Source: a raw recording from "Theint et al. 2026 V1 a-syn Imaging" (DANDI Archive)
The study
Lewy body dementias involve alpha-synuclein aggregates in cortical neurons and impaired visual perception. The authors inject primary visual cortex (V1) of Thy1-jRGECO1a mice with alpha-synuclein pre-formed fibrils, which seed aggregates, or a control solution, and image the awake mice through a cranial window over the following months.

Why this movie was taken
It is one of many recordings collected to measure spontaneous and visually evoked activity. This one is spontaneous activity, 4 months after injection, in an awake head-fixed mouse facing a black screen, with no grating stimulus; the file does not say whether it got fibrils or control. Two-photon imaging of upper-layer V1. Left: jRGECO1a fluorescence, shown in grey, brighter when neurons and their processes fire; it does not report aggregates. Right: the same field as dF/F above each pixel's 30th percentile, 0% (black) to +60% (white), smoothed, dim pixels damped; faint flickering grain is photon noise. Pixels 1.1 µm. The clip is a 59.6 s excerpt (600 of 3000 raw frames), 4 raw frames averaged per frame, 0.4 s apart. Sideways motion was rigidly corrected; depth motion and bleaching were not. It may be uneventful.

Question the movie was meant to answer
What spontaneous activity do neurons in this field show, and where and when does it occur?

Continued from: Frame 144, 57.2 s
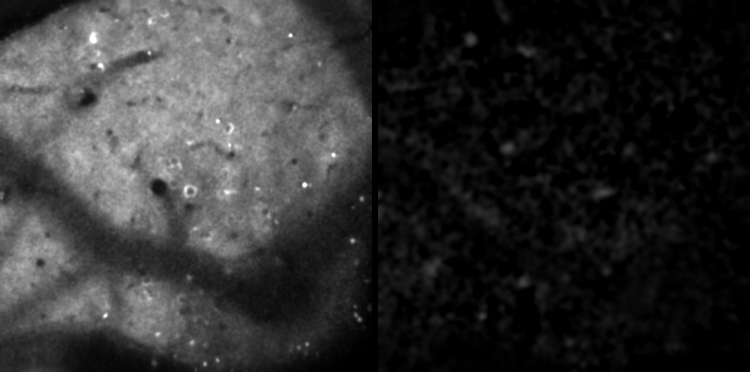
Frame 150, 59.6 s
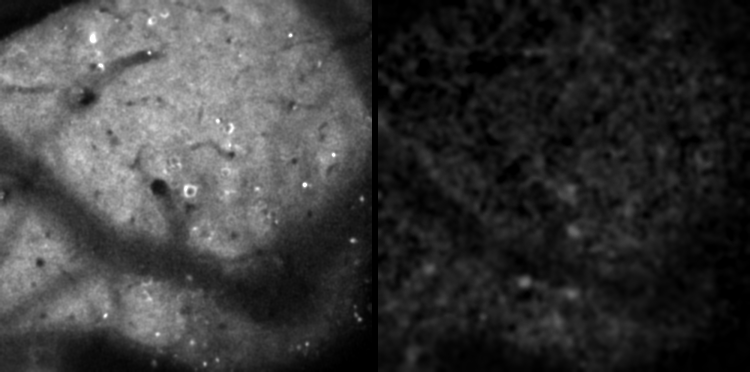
A few neurons fire again out of near silence before the neuropil begins to rise. The neuron beside the small round vessel rebounds twice from its remnant: weakly at 57.6 s, fading to baseline by 58.4 s, and more strongly at 58.8 s, then declining over two frames. Clearance cannot produce a rebound, so it probably fired again at least once, although its signal sits slightly off its usual place at 58.8 s, which suggests the tissue had shifted.

The crescent-shaped cell beside the ringed cell across the large vessel brightens at 58.4 s and stays raised to the end. More than a second of signal suggests repeated spikes, but it lies at the vessel's edge and its irregular course could partly reflect movement.

Near the centre, the ringed cell that fired at 48.8 and 53.2 s is raised at 58.4 and 58.8 s as its ring brightens, then falls by 59.2 s. A few spikes are likely, but refocusing is possible. The spot at the penetrating vessel's edge is unconvincing.

The neuropil climbs gradually from 58.8 s and is weakly raised on both sides of the large vessel by 59.6 s, when the ringed neuron at the edge of the field brightens too. Growing synaptic drive or slow depth drift could explain this. The clip therefore ends with sparse, staggered firing, not a synchronous burst.

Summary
Excitatory neurons in upper-layer V1 fire from recurrent input and internal state even before a black screen. Each spike burst admits calcium that brightens jRGECO1a, and clearance then dims it. In this mouse a few visible cells took turns firing, usually for about a second or less, and most of the active ones fired repeatedly. The neuron beside the small round vessel burst at 1.2 s, fired at 28.0 s, burst strongly at 56.4 s and rebounded after it. Another cell across the large vessel burst at 1.2 s and was active again at 12.4 s; a third was active from 3.6 to 5.6 s and several times later. Two adjacent neurons burst at 17.6 s and then alternated until 19.2 s. A ringed neuron at the field's edge burst repeatedly from 18.4 to 22.8 s. The ringed cell beside the penetrating vessel fired at 10.0 s, stayed raised from 22.0 to 23.6 s, and probably fired at 52.4 and 54.4 s. The bright cell beyond it was raised many times, most clearly at 20.8 s. A ringed cell near the centre fired at 48.8 s and probably at 53.2 s. Long thin processes lit up briefly at 18.4, 30.4 and 56.4 s. Neuropil, pooling many dendrites and axons, rose briefly, notably at 3.2, 17.6, 41.2 and 56.4 s, the last being the largest, with near silence between. Tissue movement accompanied many of these rises.

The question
The movie answers it partly. Spontaneous activity is sparse, brief and staggered, in scattered single cells with repeat participants, and no synchronous bursting of many cell bodies appears. The clearest sites lie across the large vessel (1.2, 3.6 to 5.6, 21.2 to 22.8, 56.4 to 56.8 s), on its near margin (17.6 to 19.2 s), beside the penetrating vessel (10.0, 22.0 to 23.6 s) and near the centre (20.8, 48.8 s). Quiet periods include 21.6, 32.0 and 40.8 s and much of 42.4 to 48.0 s. Neuropil timing is visible, but its cause is not: depth motion is uncorrected, and arousal and running are not shown. Spike counts cannot be read, few cell bodies are resolved, and one minute from an animal of unknown treatment says nothing about fibril effects.

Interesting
1. The adjacent pair burst together at 17.6 s, then alternated: one rose again at 18.4 s while the other fell, and the other followed at 19.2 s. They may share input yet spike partly independently. I am confident of the renewed firing, but not of shared input. Correlating their activity over the full recording against distance-matched pairs, with faster imaging, would test it.

2. The ringed cell was active near 23 s in almost dark surroundings, whereas neuropil rose at 3.2 s without a clear somatic transient. Neuropil may partly report processes of cells outside this plane, such as layer 5 tufts: Thy1-jRGECO1a lines typically express more strongly in layer 5 than in layer 2/3 (PMC6181368). Confidence is moderate for the first case and low for the second. Volumetric imaging with a calcium-insensitive reference fluorophore, pupil and running records would separate drive from movement.

3. Processes lit up for roughly 80 to 100 µm at 18.4, 30.4 and 56.4 s and largely faded within 0.4 s. They could be dendrites carrying back-propagated or local spikes; in layer 5 cells of awake V1, nearly all tuft transients coincide with activity in the trunk and soma (PMC6974354), so the parent cells may have fired out of view. The 30.4 s case, with dark surroundings, is the least explained by neuropil, but movement into focus is possible in all three, so confidence is low. Fast imaging of the dendrite and its soma, with sparse structural labelling, would decide.

